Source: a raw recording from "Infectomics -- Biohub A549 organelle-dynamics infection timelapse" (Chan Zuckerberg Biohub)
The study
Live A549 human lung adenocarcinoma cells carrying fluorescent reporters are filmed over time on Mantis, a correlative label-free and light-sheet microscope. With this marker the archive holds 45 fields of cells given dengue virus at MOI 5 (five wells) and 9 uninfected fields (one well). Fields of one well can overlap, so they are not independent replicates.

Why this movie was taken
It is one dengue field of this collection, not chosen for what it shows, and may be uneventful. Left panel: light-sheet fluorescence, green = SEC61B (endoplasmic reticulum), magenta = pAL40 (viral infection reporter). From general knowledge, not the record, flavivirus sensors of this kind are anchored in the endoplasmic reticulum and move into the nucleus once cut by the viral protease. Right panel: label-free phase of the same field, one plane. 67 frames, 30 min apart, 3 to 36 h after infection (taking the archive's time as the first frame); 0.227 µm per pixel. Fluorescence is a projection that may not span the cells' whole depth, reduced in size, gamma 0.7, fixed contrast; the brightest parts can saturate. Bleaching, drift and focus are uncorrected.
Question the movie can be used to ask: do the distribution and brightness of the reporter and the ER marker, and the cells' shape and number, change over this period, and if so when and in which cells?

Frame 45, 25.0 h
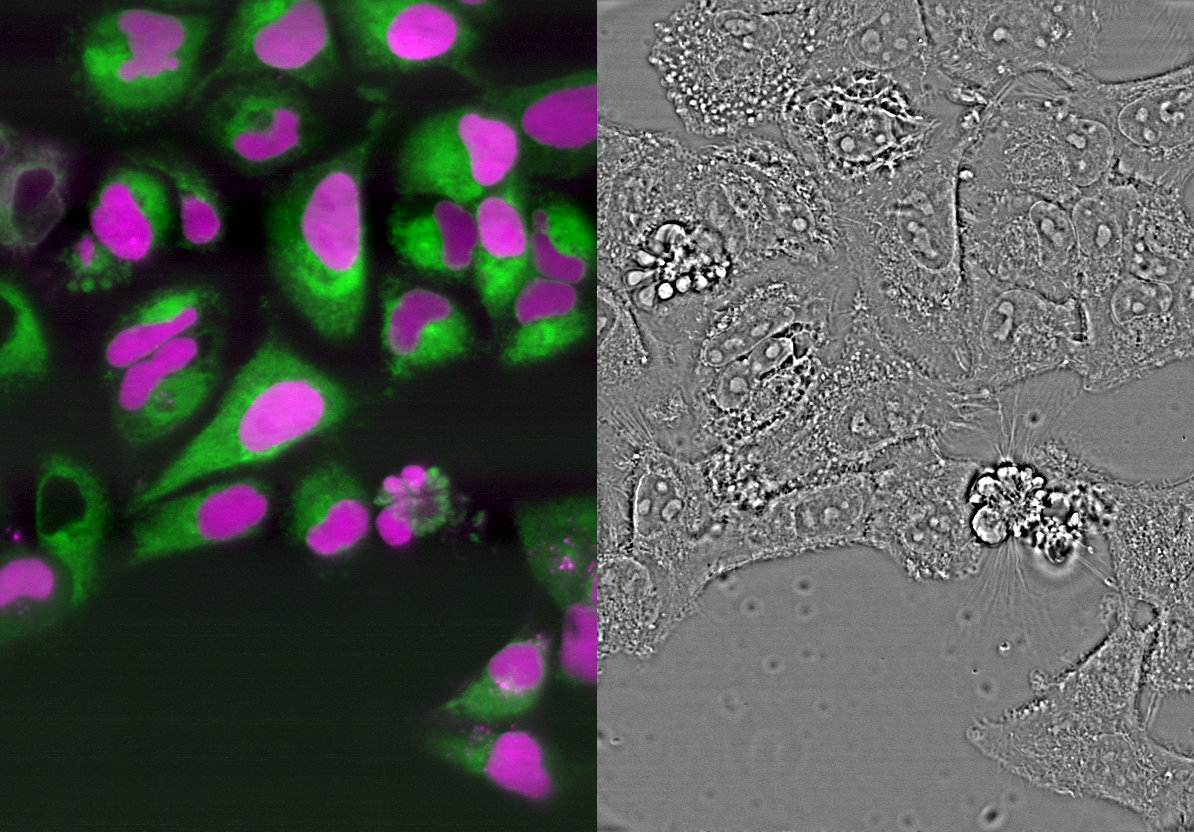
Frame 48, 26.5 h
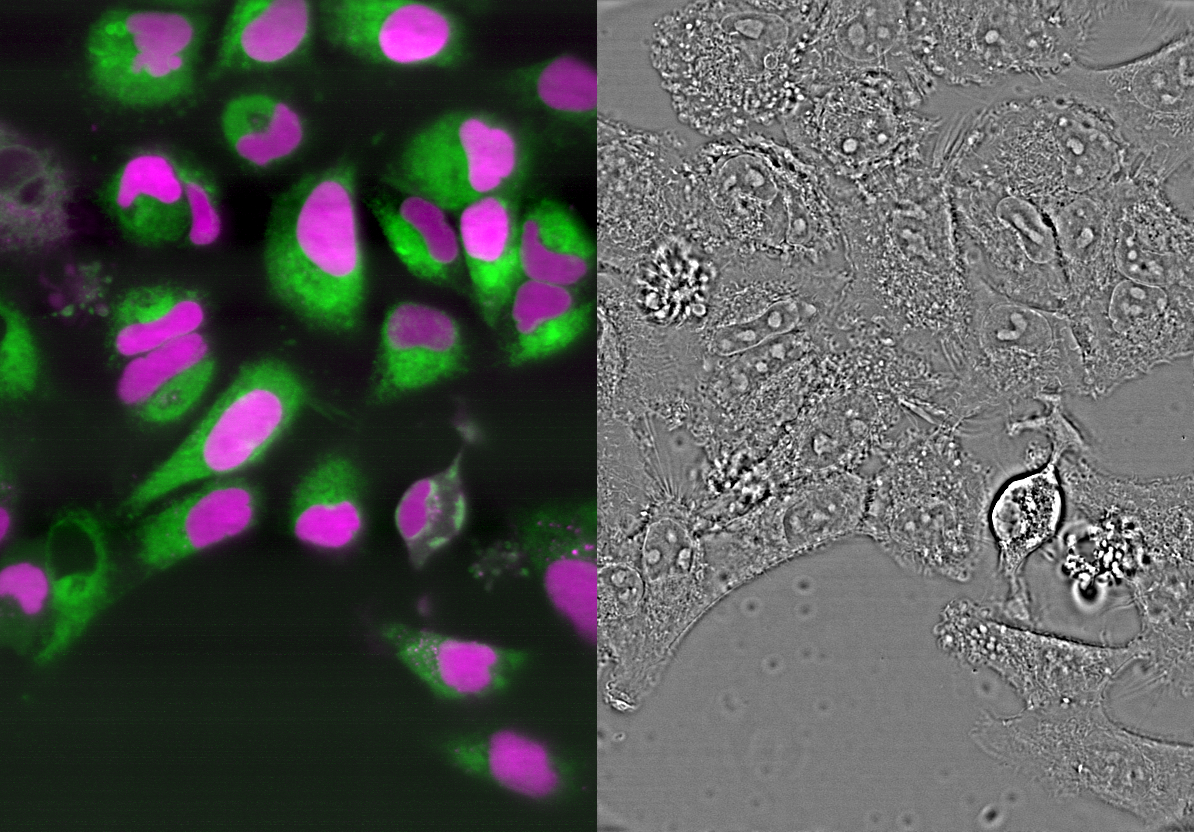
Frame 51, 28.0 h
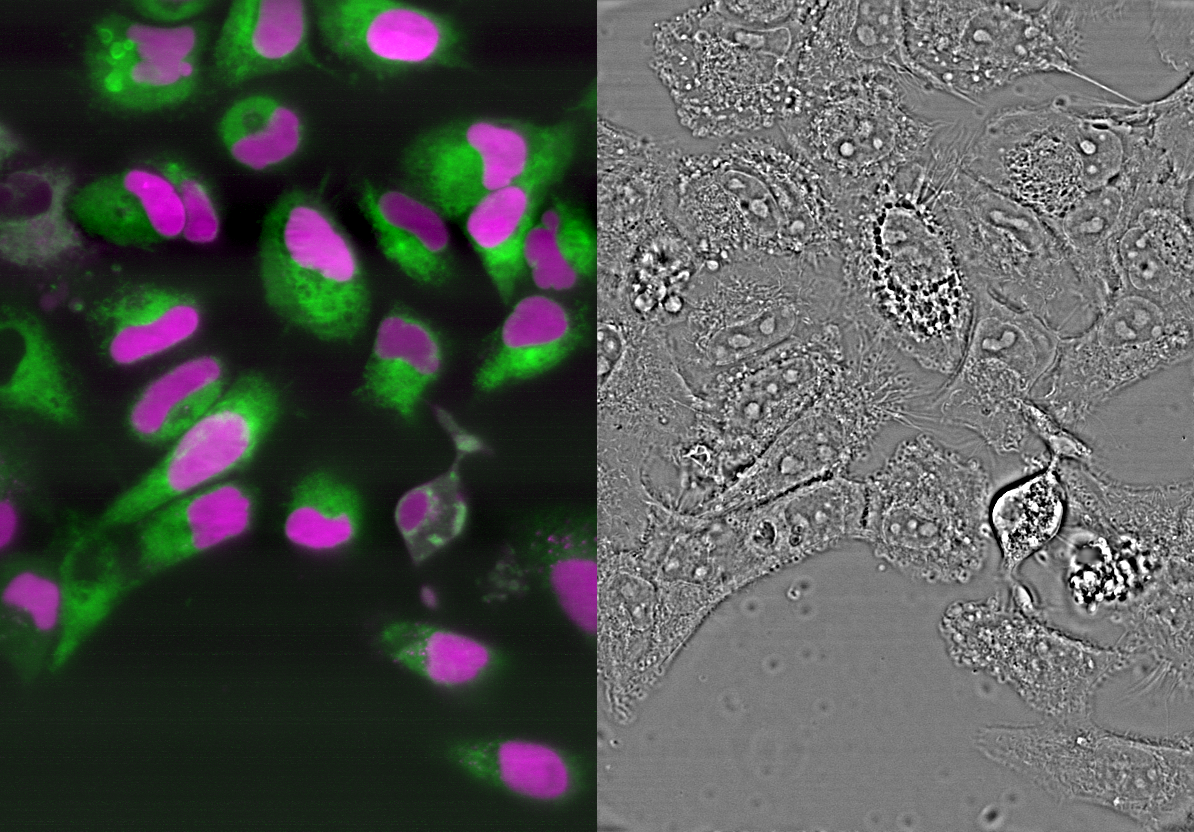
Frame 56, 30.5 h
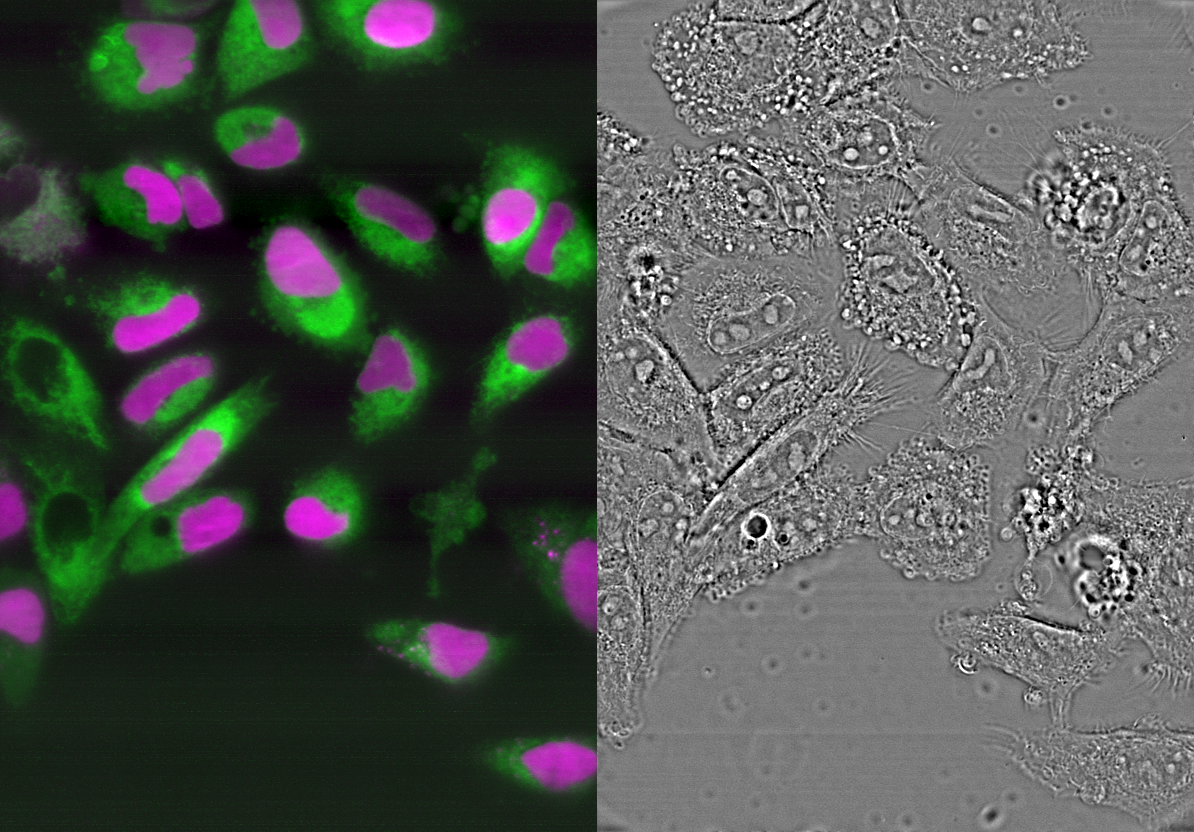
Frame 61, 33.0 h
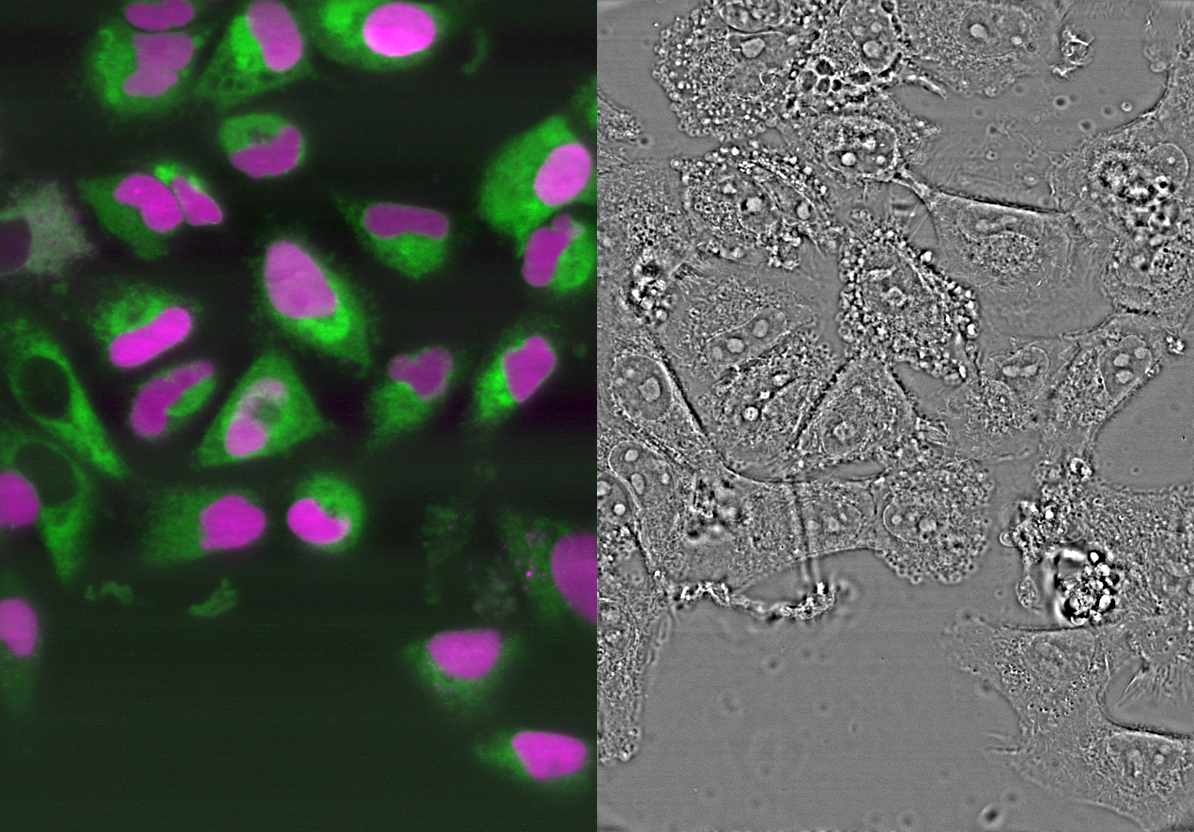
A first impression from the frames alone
Divisions stop after about 25 h in reporter-positive cells, and the only late rounding candidate followed through its cycle is a reporter-poor cell. Seen: the notes record roughly a dozen or more divisions between 6 and 25 h, many in pAL40-positive cells, then no confirmed division from 25.5 to 36 h although open space remains. The central sisters born near 8 h and the topmost pair born near 12 h have not divided by 36 h. One reporter-poor left-edge cell, born by 12.5 h, rounds at 36 h, about one ordinary A549 cycle later. Inference: infected cells may complete a cycle already under way and then fail to enter another mitosis, while an uninfected or reporter-poor cell continues. Stress, phototoxicity or chance in a small field could also explain it, and a partly visible left-edge cell may be rounding late too.

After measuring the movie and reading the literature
Dengue-infected lung cells stop dividing after a day
In one film of dengue-treated lung cells about fourteen cells divide in the first day, then none of roughly twenty cells with viral reporter in the nucleus is seen to divide in the last eleven hours, while cells in two fields of the one untreated well keep dividing; why they stop was not tested.

A549 cells round up and divide about once a day. In this dengue-treated field they do so for the first day, then stop. Viewing every frame, I found about 14 divisions up to 25 h, some in cells whose viral reporter was already nuclear, and 0 confirmed divisions from 25.5 to 36 h among about 20 reporter-positive objects. Late round objects are dying or vacuolated cells. The observation stands.

What could not be tested comes first. Lineages were not followed from reporter entry, no DNA or cell-cycle marker was imaged, and all uninfected fields come from one well. The cause and the stage of the stop are therefore inferred.

In two uninfected fields, divisions continue after 25 h, about 10 and 15 by eye. Light damage, age or crowding alone is thus unlikely. But one of these fields was nearly silent from about 19.5 to 27 h, so a gap in one small field can partly reflect synchrony.

A detector blind to reporter colour found 50 of 73 labelled divisions. Before and after 25 h it gave 14/2, 8/1, 14/0 and 8/3 in four dengue wells, against 20/15 in two uninfected fields (P = 0.002; 0.006 without the main movie). Three things weaken this. The threshold was chosen after seeing results, and at a looser one the contrast shrinks to 64/19 against 35/21. Well B4 (3 of 11 late) matches one uninfected field (4 of 16). Events in one field are not independent. Of the six late dengue hits, four look false, one is an apparent division in a cell with little nuclear reporter (B3, 28 h), and one a possible rounding with almost no red (B4, 29 h); these were judged from numbers, not pictures.

The first reader's exception needs correction. The left-edge cell rounds at 35-36 h without visible daughters and lacked sensor from the first frame. It is sensor-negative, not shown to be uninfected.

Fluorescence projection, single-plane phase and 30-minute sampling could hide a division, but apply equally to the uninfected fields; debris from dying cells could hide more in dengue fields. Neither readily explains no new pair among 20 visible nuclei.

The best explanation is that infection, directly or through sickness, ends proliferation after about a day; a specific arrest is plausible, not shown. The nearest result, in the same cell line, is the loss of CDK1, cyclin B1 and Aurora kinases at 28 h, read by its authors as a block at G2/M or in M phase (PMC3966871). This film adds only live timing and early division of reporter-positive cells. Lineage tracking across all 54 fields, with more uninfected wells, would be decisive.

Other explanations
1. Phototoxicity, culture age or crowding alone: about 5%. Uninfected fields, imaged alike and covering as much area or more late on, keep dividing. A greater light sensitivity of infected cells is not excluded.
2. Synchrony or chance: about 10%. For: field_A_2_002001 is quiet for about 7.5 h. Against: the lull is about 11 h here and the late share is low in B3 and A4 too.
3. General sickness and death rather than regulated arrest: contributes, about 40% as main cause. Deaths occur from 18 h; magenta objects fall in B3 from 26 to 17 and in A4 from 29 to 21 between 25 and 36 h. But they stay at 20-22 in the main movie without divisions.
4. Innate or paracrine response halting the whole well: not excluded. The B3 event at 28 h argues weakly against it.
5. Well effect: about 10%. Only A2 is uninfected, so well and treatment cannot be separated.
6. The left-edge cell continues because it is uninfected: not testable; it lacks sensor from the start and is not seen to finish dividing.

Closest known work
NEAREST: PMC3966871 (opened). SILAC proteomics of DENV-2-infected A549 cells at 28 h, 100% infected: CDK1, CDK2, CDK4, cyclin B1, Aurora A and B, PLK1 and Ki-67 fall; the authors say this "points to a blockage during the G2/M phase or during progression or exit from M phase". Same: cell line, dengue, time. Differs: bulk protein, no divisions filmed; serotype here unknown. It also cites no cell-cycle effect in Huh-7 and more mitotic cells in endothelium. Left as new: only live timing, with early divisions in reporter-positive cells.
PMC9640912 (opened passages): ER-anchored nuclear-targeted reporter in U2OS, nuclear entry from about 8 h, filmed about 20 h. Same reporter principle; no division result in the passages returned.
PMC5303270 (opened passages): DENV-2 in HeLa gives extra centriolar foci, multipolar and mispositioned spindles; fixed cells, no division rate over time.
PMC5180086 (abstract only): Zika reduces proliferation and causes mitotic abnormalities in neural progenitors; other virus and cells.

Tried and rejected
A first detector without temporal context gave many late hits on dying clumps in the main movie (36-55 early, 40-49 late), against the reading if taken at face value; it was rebuilt with frames 3 before and after and hard negatives. Its thresholds were not fixed in advance; 0.35 was chosen after seeing the table, so results at 0.25 and 0.45 are given too. Magenta object counts are unreliable early because ER puncta are included. Viewing late B3 and all of A4 and B4 failed at the picture limit. The left-edge cell was rejected as an uninfected comparison.

